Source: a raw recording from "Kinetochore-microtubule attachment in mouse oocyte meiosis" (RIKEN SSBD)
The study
The authors ask how the stability of attachments between kinetochores and microtubules is regulated over time and space during meiosis I in mouse oocytes. They consider bivalent stretching, Aurora B/C kinase, Cdk1, the phosphatase PP2A-B56 and phosphorylation of BubR1.

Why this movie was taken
It is one of a set, filed under Figure 6A-C, of live oocytes expressing mEGFP-BubR1, either wild type or a mutant (3A in the archive). Which form this oocyte had is not recorded; "BubR1-CAD" in the file name does not settle it. Left panel: confocal fluorescence, a maximum projection of 17 planes 1.5 µm apart, with mEGFP-BubR1 in green and H2B-mCherry (chromosomes) in magenta. Right panel: transmitted light, middle plane only. The field is 30 µm, so only part of the cell may be seen, and depth is lost in the projection. There are 64 frames about 15 min apart, 0 to 943.6 min; 14 are missing and black. The starting stage and any treatment times are not recorded. Whole-field jumps are probably re-centring. Images are smoothed, contrast is fixed per channel for this movie alone, and bleaching is uncorrected.

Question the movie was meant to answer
How do the chromosomes and the BubR1 signal behave over time in an oocyte expressing this BubR1 construct?

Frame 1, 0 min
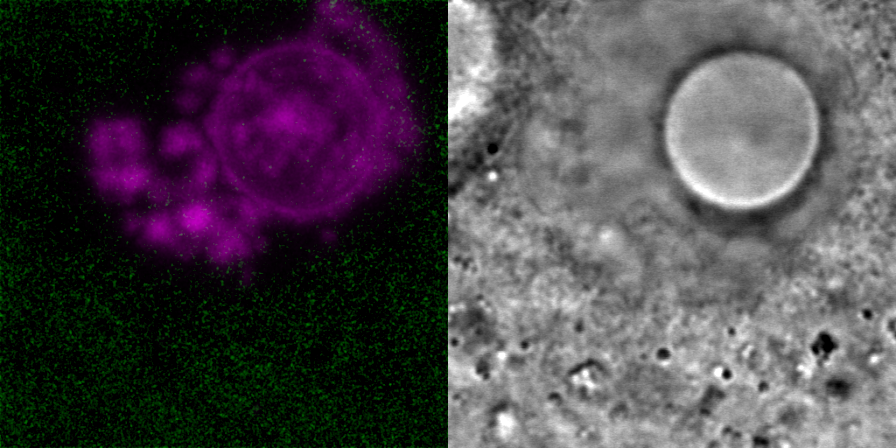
This is a mouse oocyte still in prophase I arrest, with its nucleus, the germinal vesicle, intact. The transmitted-light panel shows a smooth nuclear area holding one large spherical nucleolus, set in granular cytoplasm. H2B-mCherry marks chromatin forming a rim around the nucleolus and clumps beside it, so the bivalents are not yet individually resolved. The rim suggests the "surrounded nucleolus" state typical of fully grown oocytes competent to resume meiosis, and signal over the nucleolus's face is at least partly chromatin above and below it, flattened by the projection.

mEGFP-BubR1 is faint and speckled, close to noise, but sparser around the chromatin than in the cytoplasm. It is probably mostly cytoplasmic and kept out by the nuclear envelope, and no kinetochore foci are visible.

From other work, Cdk1 activation breaks down the envelope, a spindle assembles, and bivalents are stretched between its poles. BubR1 binds kinetochores, supports the spindle checkpoint and, when phosphorylated, recruits PP2A-B56. That phosphatase opposes Aurora B/C, which destabilises attachments. The 3A mutant presumably blocks this phosphorylation, but this oocyte's construct is unknown. The movie can show when BubR1 reaches kinetochores, whether bivalents align, and whether they separate; it does not measure attachment stability directly.

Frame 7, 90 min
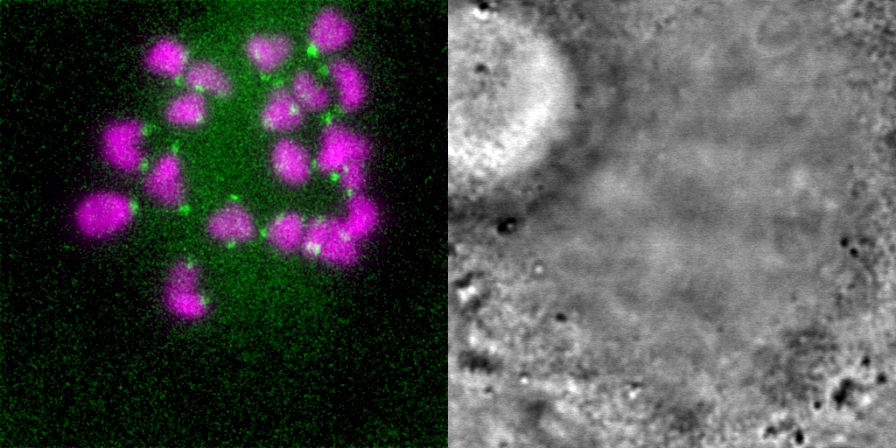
The oocyte has left prophase arrest and entered early prometaphase I. The envelope still seems intact at 15 min, but by 30 min the nuclear outline has gone and the nucleolus has shrunk to small remnants, so envelope breakdown falls between these times, presumably driven by rising Cdk1 activity. The chromatin collapses into a condensed mass, then resolves into compact bivalents by 60 min.

mEGFP-BubR1 already gathers in a few patches along the nuclear edge at 15 min, while the nuclear interior still excludes it, so this clustering begins in the cytoplasm before the envelope opens. By 30 min the signal fills the former nuclear area, with patches around the chromatin, and by 60 min it forms distinct foci on the bivalents, consistent with loading onto newly exposed kinetochores. This supports its earlier exclusion by the envelope, though continuing synthesis may add to the brighter signal.

By 90 min the bivalents have spread into a loose ring around a chromatin-free centre containing diffuse BubR1. In other mouse oocytes, chromosomes move over the surface of a spherical microtubule mass into such a ring, the prometaphase belt [PMC12457643]; that probably happens here, although microtubules are unlabelled. Foci point in various directions, so the bivalents share no clear spindle axis yet.

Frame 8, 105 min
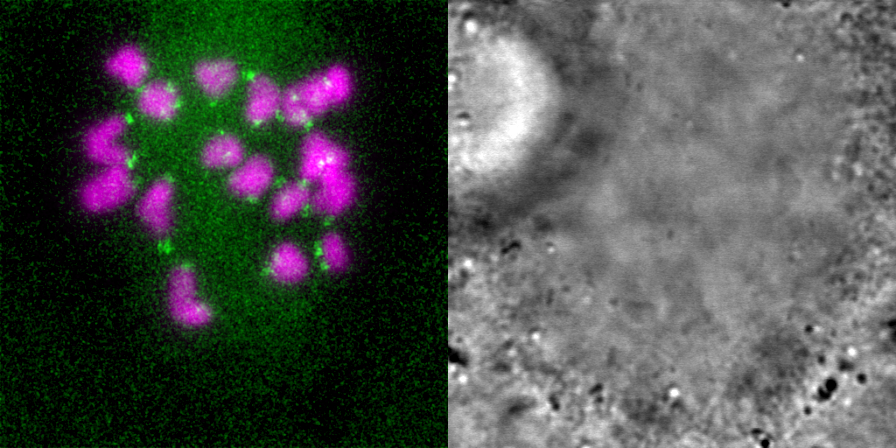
The oocyte remains in prometaphase I, with its bivalents rearranging but not yet aligned. The ring seen at 90 min is less regular: two bivalents now lie across the formerly open middle, while others remain around the periphery. Microtubule motors are probably moving the chromosomes over the surface of the microtubule mass, though bivalents above or below it could also project onto its centre.

mEGFP-BubR1 foci persist at kinetochores, as expected while attachments are immature. Several bivalents carry foci near opposite ends, and one at the ring's edge has a bright focus just beyond its chromatin, a possible early sign of pulling, but axes still point in mixed directions, so shared biorientation is not established.

The diffuse BubR1 zone extends past the bivalents on two opposite sides, within organelle-poor cytoplasm. This may be the spindle region beginning to elongate, but without a tubulin marker its poles cannot be identified.

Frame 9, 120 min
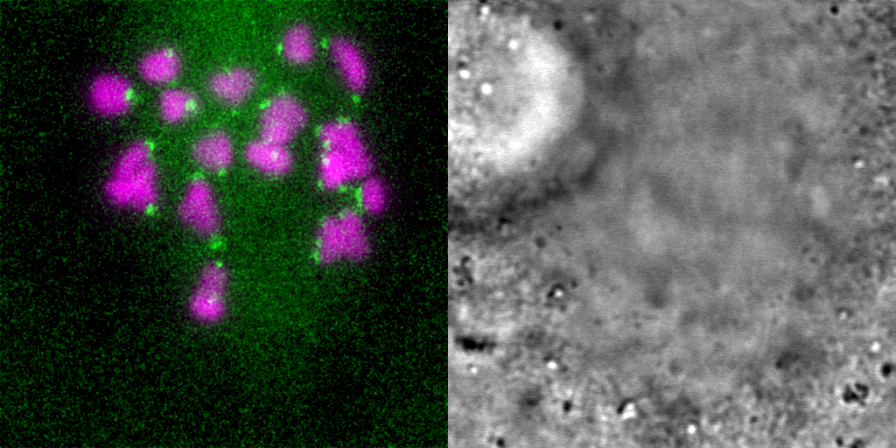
The oocyte is still in prometaphase I: its bivalents are changing neighbours and turning, but they have not gathered into a plate. Most still lie along the flanks of the diffuse BubR1 zone, with a few projecting over its middle, as expected if they are sliding over a microtubule mass.

Orientation is becoming somewhat more ordered. On both flanks, many mEGFP-BubR1 foci sit on the chromatin side facing the central zone, so kinetochores probably contact microtubules there while the arms are pushed outward. One flank group has foci at both ends, roughly along the zone's long axis. Nearby, an elongated bivalent tapers toward a focus beyond its tip, much as at 105 min, which strengthens the case for local pulling. Others carry only one visible focus or point elsewhere, so biorientation is not general.

The persistent foci show that kinetochores retain BubR1, but not whether their attachments are stable or which construct is expressed.

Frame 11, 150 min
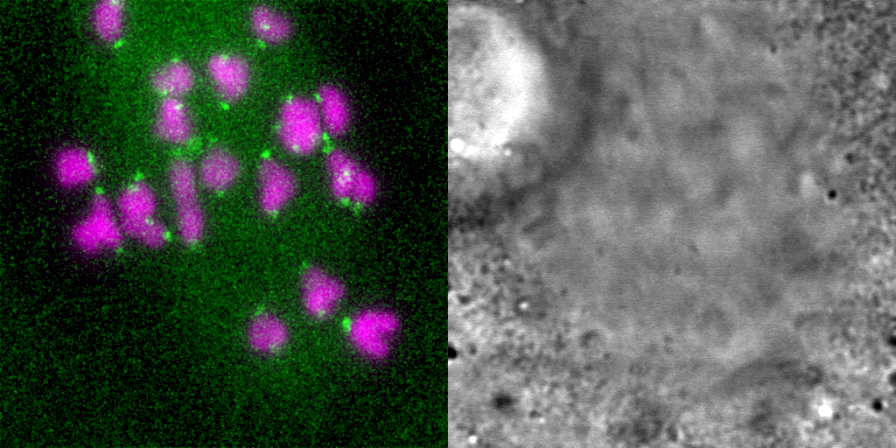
The oocyte is still in prometaphase I, but some bivalents are now coming under tension from both ends while congression remains incomplete. By 135 min two flank bivalents have become parallel rods with mEGFP-BubR1 foci near both ends. At 150 min one is still a rod, and a bivalent nearer the middle has tapered ends with a focus at each. This is better evidence for local biorientation than the earlier single-ended tapering: homologous kinetochores are probably being pulled apart while chiasmata hold them together. The rods lie roughly along the diffuse BubR1 zone, suggesting a bipolar spindle axis is emerging.

Alignment has not followed. By 150 min three chromatin bodies lie well away from the others, toward one end of the zone, probably carried there by poleward movement or spindle elongation. Rounder bivalents elsewhere show no clear stretch, though some may be seen end-on. BubR1 foci persist even on stretched bivalents, so stretching has not yet removed the protein from kinetochores.

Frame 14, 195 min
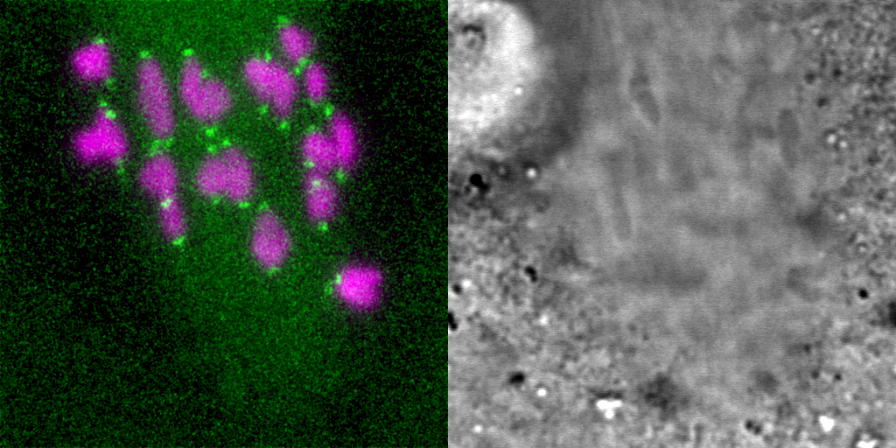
The oocyte is still in prometaphase I, but biorientation has spread to more bivalents, with their long axes now roughly following one direction. Several bivalents have mEGFP-BubR1 foci at opposite ends, often just beyond the chromatin. A broad central body has two foci on each of its opposite faces and is probably two side-by-side bivalents overlapping in projection. This fits homologous kinetochores being pulled toward opposite poles while chiasmata hold them together, and strengthens the case for a bipolar spindle. Diffuse BubR1 extends along the same axis, where transmitted light now shows faint lengthwise rods and streaks.

Congression is advancing more slowly than orientation. Two outlying bodies remain at 165 min; by 195 min only one is clearly isolated, its foci facing the diffuse zone, suggesting that it has not bioriented. The others remain staggered along the axis rather than forming a plate. BubR1 stays bright on stretched bivalents, so tension has not visibly cleared it.

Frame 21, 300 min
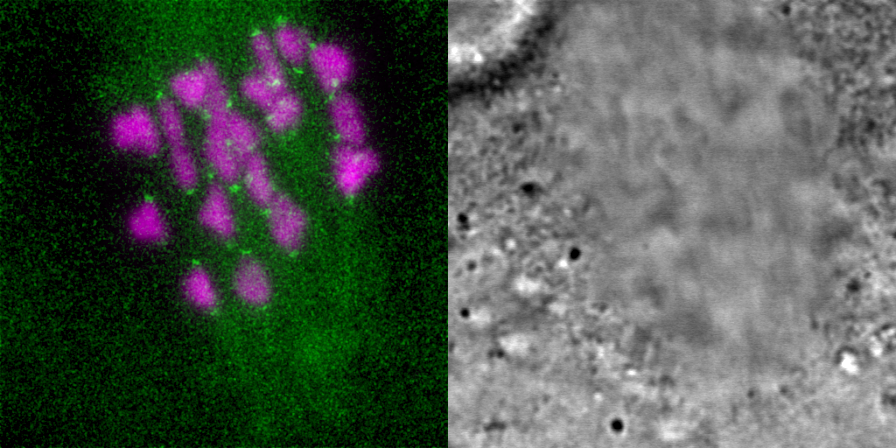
The oocyte is still in prometaphase I. Its bivalents move along the spindle axis without holding a plate, so biorientation and congression remain uncoupled for many of them. By 225 min the isolated body has probably joined one flank, where a bright body with foci on both sides sits among its neighbours, but two others lie toward the opposite pole. By 255 min the bivalents form one broad group with no isolated outlier, several drawn out into long rods along the axis. This gathering does not hold: by 285 min several are scattered toward the first pole again. One lobed body there then appears to travel several micrometres back to the flank group by 300 min, leaving two bivalents trailing. Such reversals suggest that attachments are being lost and remade or pulls are unbalanced, although gaps in the record prevent following individuals.

mEGFP-BubR1 foci keep their number but fall by about a quarter in strength between 255 and 285 min. The diffuse spindle-region signal falls less, by roughly a tenth to a fifth, over the same interval, so part of this drop is shared by the whole BubR1 signal. Some shedding as attachments mature is possible, but this step alone does not show it.

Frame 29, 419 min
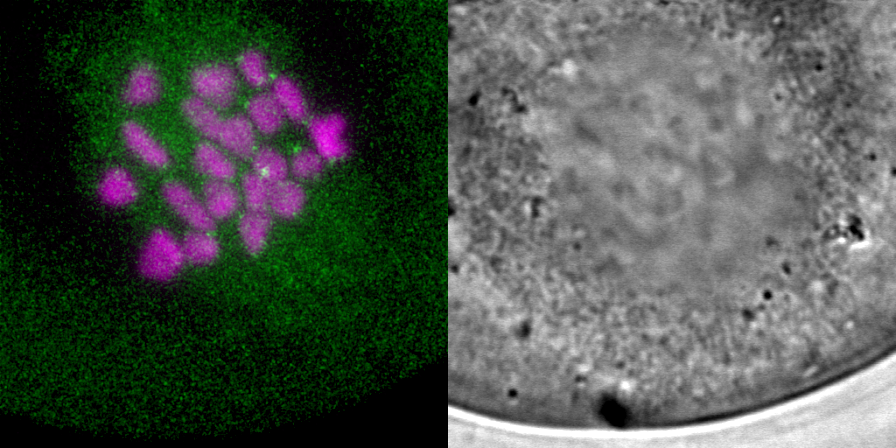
The bivalents congress further between 315 and 374 min, then the spindle probably tilts. Outliers on both polar sides approach the main group, and by 374 min most bivalents form a broad band, about 12 µm deep along the spindle instead of 15 µm, with many stretched along its axis; one straggler rejoins afterwards. This suggests chromosome pulls are becoming balanced, after the reversals seen earlier. The oocyte's edge comes into view from 344 min and lies about 18 µm from the bivalents by 374 min, so the spindle may be moving toward the cortex.

By 419 min about 20 mostly separate chromatin bodies form a rounded array, and many rods look shorter. The organelle-poor region has also become rounder, its lengthwise streaks replaced by loops. A plate turning partly toward the viewer explains all three better than scattering. The long rod at 404 min is replaced by two bodies in line, which could mean local homologue separation or two overlapping bivalents parting. There are no two poleward sets, so anaphase is not established.

mEGFP-BubR1 foci lose about a third of their strength between 315 and 404 min while the diffuse signal stays level and H2B hardly changes. Bleaching of the whole BubR1 pool or a change in depth would not do this, so kinetochores are probably shedding BubR1 as attachments mature. Foci are sparse by 419 min, with one bright exception near the centre, although the changed viewing angle may contribute to that last step.

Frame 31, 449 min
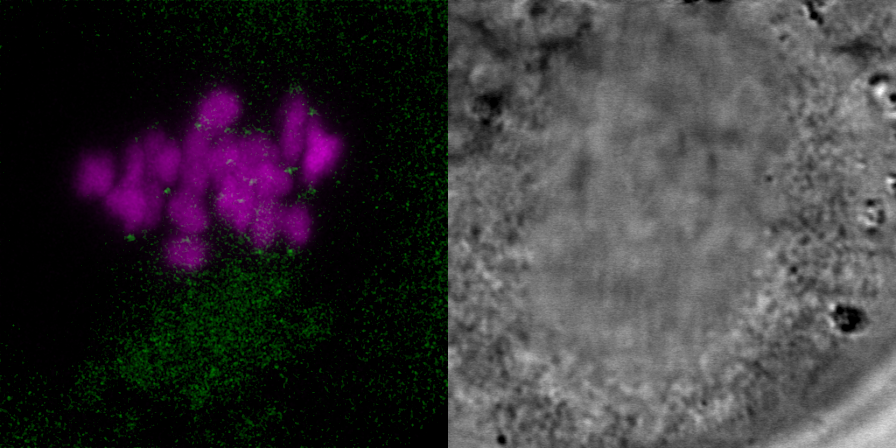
The bivalents remain joined in meiosis I and probably form a loose metaphase-like plate, which swings from a tilted view to a nearly edge-on one as the spindle rotates. At 434 min about 19 separate, mostly short bodies fill a rounded array, close to the 20 bivalents of a mouse oocyte, so the homologue separation considered at 404–419 min now looks unlikely. By 449 min the bodies overlap in a broad, uneven band, while the organelle-poor region is longer, extending to both sides of it. A few bivalents project from the band, so alignment is imperfect, and no two poleward sets indicate anaphase.

Small mEGFP-BubR1 foci are visible along both edges of the band, some at bivalent tips, consistent with sister kinetochore pairs facing opposite poles. Their apparent scarcity at 419 min therefore partly reflected the viewing angle. BubR1 has not been fully shed, but the abrupt overall dimming, with blurrier chromatin, probably reflects deeper imaging and prevents comparing amounts.

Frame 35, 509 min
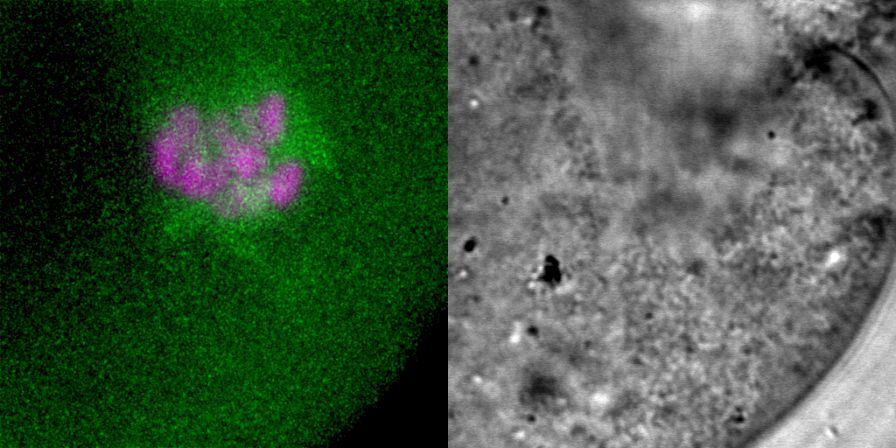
The oocyte completes alignment and enters anaphase I. At 464–479 min the bivalents tighten into an edge-on plate about 7 µm deep, many stretched along the spindle axis, with sparse mEGFP-BubR1 foci along both faces. By 494 min two chromatin sets lie across a broad, chromatin-free midzone, with nearly 8 µm between their facing edges, so homologues separated nearly synchronously within 15 min, about 7.5–8 h after envelope breakdown. APC/C activation and separase cleavage of arm cohesin probably released the chiasmata. Residual kinetochore BubR1 therefore did not prevent anaphase.

No clear foci remain at 494 min on the set fully in view or on the visible part of the other, consistent with checkpoint shutdown, although diffuse protein fills the polar region beyond each set. The cortex is indented beside the midzone, probably an early cleavage furrow. It also bulges around one set, but the other is partly out of view, so which set the oocyte will keep cannot be told.

At 509 min only one compact set is in view, surrounded by diffuse BubR1, probably the oocyte's, but re-centring leaves its identity uncertain and completed cytokinesis unproven. The brighter cytoplasm may partly reflect a changed imaging depth. Anaphase alone does not identify the construct.

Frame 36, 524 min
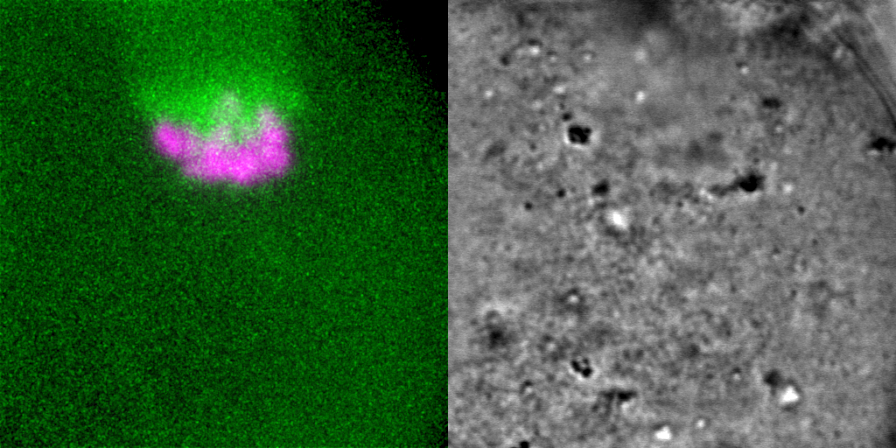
The oocyte is probably in late anaphase or telophase I, with one homologue set packing into a compact mass. The lobed, roughly ring-like set seen at 509 min is now a smoother, cup-shaped band, so the chromosomes are probably clustering, although a turn from an oblique to a more edge-on view would also change its shape. The set has extensive oocyte cytoplasm on its convex side, which strengthens the case that these are the oocyte's own chromosomes.

Diffuse mEGFP-BubR1 is enriched on the concave side, in a zone about as wide as the set that continues out of view through organelle-poor cytoplasm. This is probably the spindle midzone leading toward the polar body, though polar-body cytoplasm overlapping in projection is possible. Faint chromatin projections reach into it, perhaps trailing arms. Kinetochore foci remain absent, consistent with a silenced checkpoint. The partner set and any completed cytokinesis are out of view, and improved imaging depth probably contributes to the brighter signals.

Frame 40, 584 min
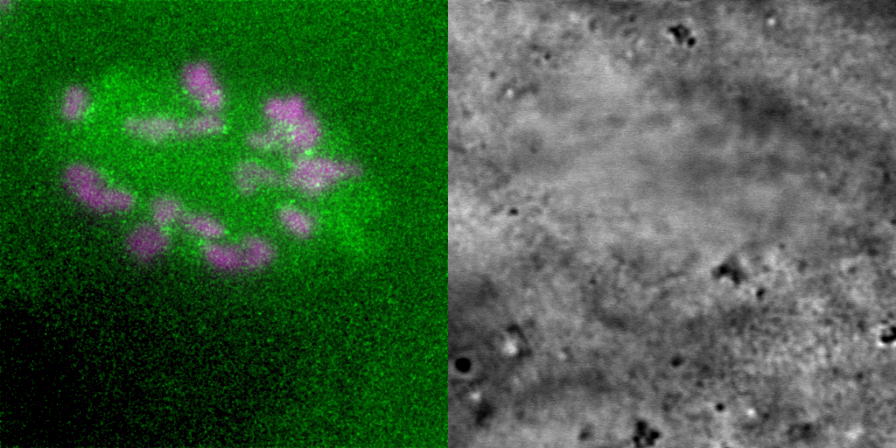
The oocyte has probably left telophase I and entered prometaphase II, building a second spindle around the chromosomes it kept. At 539 min the set is still a compact cup beside enriched diffuse mEGFP-BubR1. By 569 min it has loosened into a rounded cluster of distinguishable chromosomes; an en face view of the cup could contribute. By 584 min they are scattered over about 20 µm, roughly twice the cup's width, which a turn alone would not explain.

The chromosomes remain condensed, with no nucleus visible in recorded frames, as expected when oocytes pass between divisions without DNA replication, presumably through renewed Cdk1 activity. Each should be a dyad of two joined sister chromatids.

At 584 min many chromosomes flank an elongated, organelle-poor zone rich in diffuse BubR1, probably the growing spindle, but they form no plate. Small BubR1 foci have reappeared on several, suggesting reloading onto kinetochores with immature attachments.

Separate chromatin now shows at the edge of view, faint and blurred about 15 µm from the set at 569 min and again, cut off, at 584 min. It is probably the partner set in the polar body, although no dividing membrane is clear, so completed extrusion remains unconfirmed.

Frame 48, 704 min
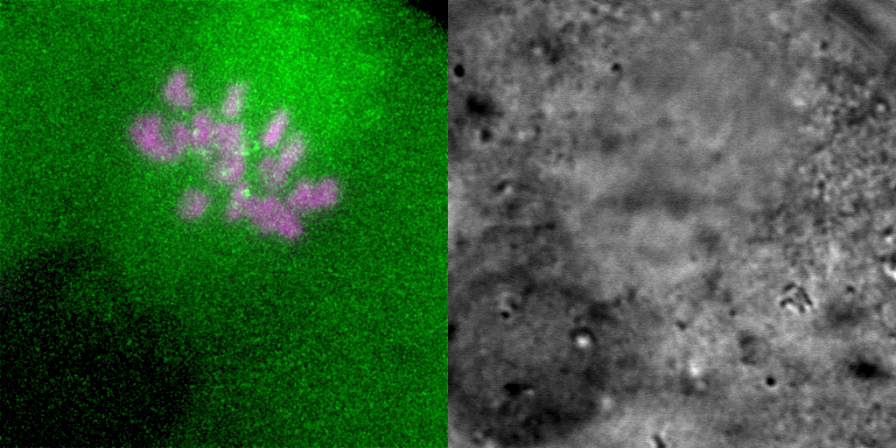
The oocyte advances through prometaphase II, gathering its retained chromosomes into a metaphase-like plate. At 599 min they are still scattered, including single outliers toward each end of the diffuse mEGFP-BubR1 zone. By 614–644 min most form a band across the elongated organelle-poor region, and the remaining straggler is beside the group by 689 min. Congression was therefore faster than in meiosis I, probably helped by a spindle that became bipolar early.

By 704 min the chromosomes look more separate, and the organelle-poor region is rounder. Spindle tilt is more likely than loss of alignment, with no two poleward sets to indicate anaphase II.

Bright BubR1 foci at 599 min become small and sparse while the diffuse signal rises, consistent with shedding as attachments mature, although tilt may contribute.

From 614 to 689 min, separate chromatin lies about 14–16 µm from the plate, opposite the brighter diffuse zone. It keeps its distance while the straggler crosses to the plate. It is therefore probably the partner set in the polar body rather than unaligned chromosomes, but no clear membrane is visible around it, so extrusion is not proven.

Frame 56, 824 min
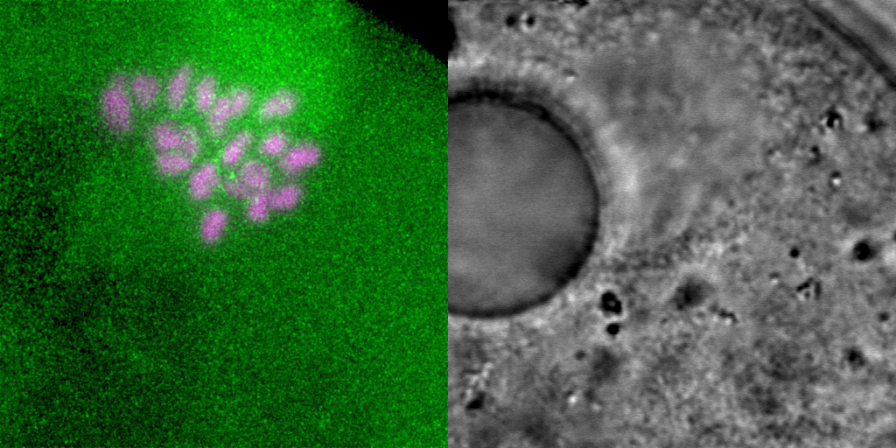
The oocyte remains in meiosis II without separating its sister chromatids, increasingly consistent with metaphase II arrest, which in other mouse oocytes Emi2 maintains by restraining APC/C until fertilisation. From 749 to 824 min the retained chromosomes stay condensed in one array of about 18–20 ovals, close to the 20 dyads expected. They shift slightly, but no second set forms. Their wide spacing fits a tilted plate, although incomplete alignment is possible.

A few small mEGFP-BubR1 foci persist near the array's centre, so kinetochores keep little visible BubR1. Diffuse BubR1 remains enriched between the chromosomes and the nearby cortex, probably over the spindle.

A smooth, organelle-free sphere about 15 µm across comes into focus beside the spindle, matching a BubR1-poor area at first, and contains no visible chromatin. It is unlikely to be a polar body: a similar refractile body lay beside this oocyte's nucleus before it divided, and the other oocytes of this set carry such bodies early in meiosis I too. It is probably an oil droplet left by injection of the expression constructs, or else a large vacuole. Its blurred outline at 704 min suggests that focus, rather than sudden formation, explains its appearance.

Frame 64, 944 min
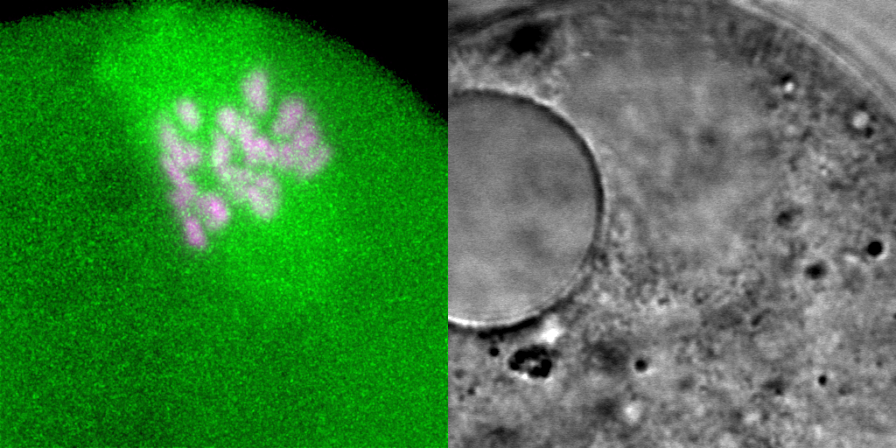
The oocyte keeps its retained chromosomes condensed in one array for another two hours, strengthening the case for metaphase II arrest. About 18–20 bodies, near the expected 20 dyads, remain separate through 899 min and overlap more by 944 min. No two poleward sets appear, so the change is probably a spindle tilt rather than anaphase II, though some local misalignment is possible.

Diffuse mEGFP-BubR1 first lies mainly between the chromosomes and the cortex. By 944 min it flanks them on both sides, within the organelle-poor region, which fits two half-spindles seen more obliquely. The few central foci at 824–839 min are no longer clear against a brighter diffuse signal, so kinetochores retain little visible BubR1, although tilt and depth may contribute.

The sphere persists without chromatin and, at 944 min, lies inside the cell's outline with cytoplasm between it and the cortex. That fits an inclusion within the oocyte, most likely an injected oil droplet, and does not bear on polar-body extrusion, which stays unconfirmed. This construct therefore permitted homologue separation, but the movie cannot identify it.

